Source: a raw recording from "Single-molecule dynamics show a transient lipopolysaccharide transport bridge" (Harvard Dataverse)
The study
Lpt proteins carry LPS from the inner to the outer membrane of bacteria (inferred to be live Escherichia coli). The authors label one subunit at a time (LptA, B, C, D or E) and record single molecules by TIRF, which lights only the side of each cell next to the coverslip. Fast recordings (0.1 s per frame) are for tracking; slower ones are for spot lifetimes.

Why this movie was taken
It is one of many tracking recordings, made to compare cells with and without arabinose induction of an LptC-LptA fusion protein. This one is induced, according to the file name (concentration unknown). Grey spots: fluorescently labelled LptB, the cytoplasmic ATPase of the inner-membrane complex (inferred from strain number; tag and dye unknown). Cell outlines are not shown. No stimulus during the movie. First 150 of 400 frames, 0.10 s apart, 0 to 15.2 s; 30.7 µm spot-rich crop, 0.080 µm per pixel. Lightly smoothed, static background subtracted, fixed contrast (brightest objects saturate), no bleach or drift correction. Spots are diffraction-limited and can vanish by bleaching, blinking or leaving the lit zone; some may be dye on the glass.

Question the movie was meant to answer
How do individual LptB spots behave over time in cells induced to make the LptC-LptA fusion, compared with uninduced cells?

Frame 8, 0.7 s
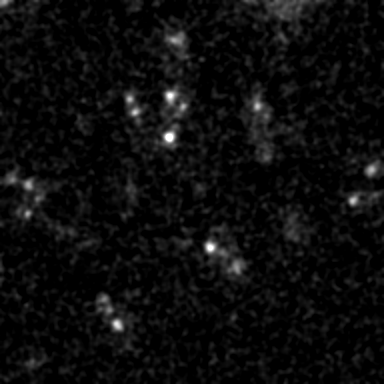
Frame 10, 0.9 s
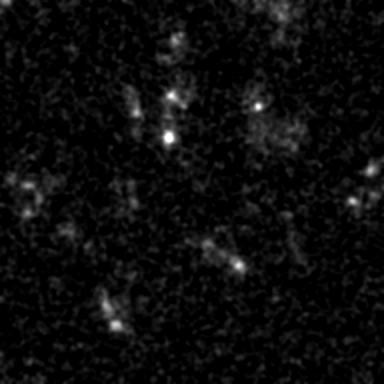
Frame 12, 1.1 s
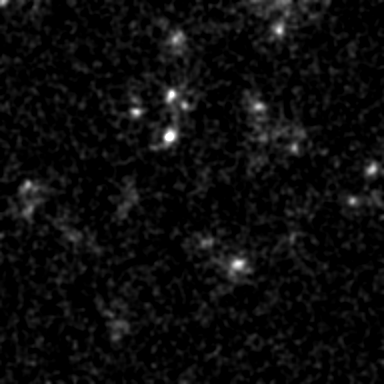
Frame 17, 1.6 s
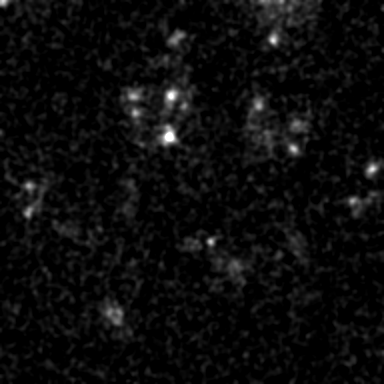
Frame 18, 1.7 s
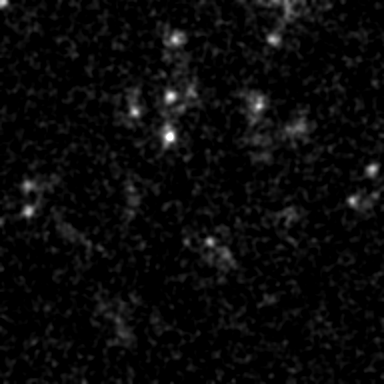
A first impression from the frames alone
LptB is repeatedly resolved at the same two sites of one cell. The notes treat the holds in this cell one by one. Read together, they fall at nearly the same two places. The lower-right site is occupied near 0.8-1.3, 2.0-2.7, 3.4-3.6 and 5.6-6.1 s. LptB is also held at 9.4-10.1 and 10.7-11.7 s about half a micrometre farther out. The upper site is occupied near 0.7-0.8, 1.8-2.2 and 3.6-5.3 s. The middle of the cell holds LptB much less often, although the haze spans it; at 13.4 s the haze extends beyond both sites, so they may not be the extreme poles. Mobile LptB2FG may stop at long-lived outer-membrane partners, such as LptDE islands or remnant LptA bridges, that mark fixed docking points. One blinking molecule could explain consecutive holds, but not two sites occupied at once. Places where the membrane lies closest to the glass could also favour these positions.

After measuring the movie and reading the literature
Spots revisit two end zones, not fixed sites
In one bacterium (or touching pair), bright spots of an LPS-transport protein reappear near both ends, but in all but one episode they are moving rather than parked, so the movie does not show fixed docking points.

The decisive tests could not be run: a second colour on LptD or LptE, an unrelated inner-membrane protein, and cell outlines for this movie. Two tests that could be run went against part of my own reading, and are given below.

LptB is the ATPase of the LPS-transport machine. If its complex bridges to the outer membrane, where LPS and OmpF are immobile once inserted (PMC11912417), it should stop. The first reader saw LptB held repeatedly at two places in one cell and proposed fixed docking points.

Reuse of two end zones is seen, in one object. The middle has 5 of 97 bright detections but over a third of the haze, and both ends are lit together in 18 frames, at chance, so one molecule cannot explain both.

'Held' fails. One of 10 episodes is immobile (frames 37-54); nine move 0.13-0.27 µm per frame. Static synthetic spots added at the same places move only 0.03-0.06 µm, so the motion is real, although one static-looking real spot overlaps the slowest episode. The upper positions lie 0.3-0.7 µm apart, apart from two that agree within about 0.1 µm; the lower positions shift outward by about 0.7 µm.

Slow diffusion with intermittent visibility is the leading account (60%), not a clean one. A free walker matches the lower series in 11-12% of runs, its three closest means in 5%, and the upper series at its measured diffusion in 6%, or 15% for staying in the zone. Some retention or optical favouring near the ends is therefore likely; its cause is untested. The haze has two ridges and a dip, so touching cells remain possible.

Elsewhere the two-zone pattern appears in 0 of 7 scorable objects, though few qualify. Reappearance near an earlier position exceeds the haze null in 5 of 5 other movies, both uninduced ones included, but blinking and static spots dominate that measure, so it shows no link to the fusion.

Processing cannot have made two moving spots, but the 150-frame excerpt, spot-rich crop, smoothing and background subtraction may exaggerate a two-zone impression, and reading separate stills hides the motion. TIRF projection merges neighbouring cells and favours membrane near the glass.

The nearest paper opened, PMC11898776, finds LptD all around the cell, new LPS avoiding old poles, and docking points apparently not limited, which counts against scarce polar docking. The source paper could not be opened.

Conclusion: end-zone reuse in one object is seen; repeated holds at fixed sites are not, and docking is untested and unlikely (8%).

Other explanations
These overlap and need not sum to 1. (1) Geometry or optics at the ends, as a contributor (50%). For: few bright spots in the middle (5 of 97). Against: the upper zone has only 7-15% of the haze; end-third preference over haze is small and uncertain (main 16 of 18 tracks vs 11.8 expected; five others pooled 27 of 32 vs 22.3). (2) Two or more touching cells (35%). For: two ridges and a dip in the haze; touching cells in sister phase overlays. Against: haze is continuous; no outline here. (3) Static dye in the upper zone for some episodes (15%). For: dim persistent spot at (210, 241.5) px beside frames 17-23 and 33-36; off-haze spots occur. Against: the bright upper spot moves. (4) Fixed docking points at LptDE or remnant bridges (8%). For: one 1.8 s stop; free diffusion fits the upper zone poorly. Against: 9 of 10 episodes mobile; the stop is about 0.5 µm from the tight pair of upper positions; no stop in the lower zone. (5) One blinking molecule for both zones: excluded by 18 frames with both lit.

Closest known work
Nearest opened: PMC11898776 (passages read). It shows new LPS entering along the cylinder and division site, not old poles; LptD-Halo around the whole periphery including poles; and concludes that OM docking points do not appear limited. Same: where Lpt bridges form. Differs: bulk labelling, no LptB tracking. Left as new: only a one-object description of LptB end-zone reuse, with no demonstrated cause. PMC11912417 (passages read): LptD in islands distributed at random; LPS and OmpF immobile once inserted. Same: supplies the islands the idea needs. Differs: no inner-membrane partner or revisits. PMC13742822 (opened, abstract-length text): structure, no tracking. PMC5957405 (search abstract only): polar Tsr. PMC10842706 and PMC5858563 could not be opened.

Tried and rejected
First script failed on an import and was redone. Rejected: duplicated frames; one emitter for both zones and linked on/off of the zones; noise or haze as the cause of the motion. The first draft called the pattern an artefact and put the ordinary explanation at 75%; no artefact was shown, and the upper-zone simulation with its own diffusion value lowers it to 60%. Could not be run: two-colour LptD/E, an unrelated inner-membrane protein, outlines for this movie, frames 151-400, raw unprocessed data. Induced vs uninduced rates were not compared because contrast is set per movie.

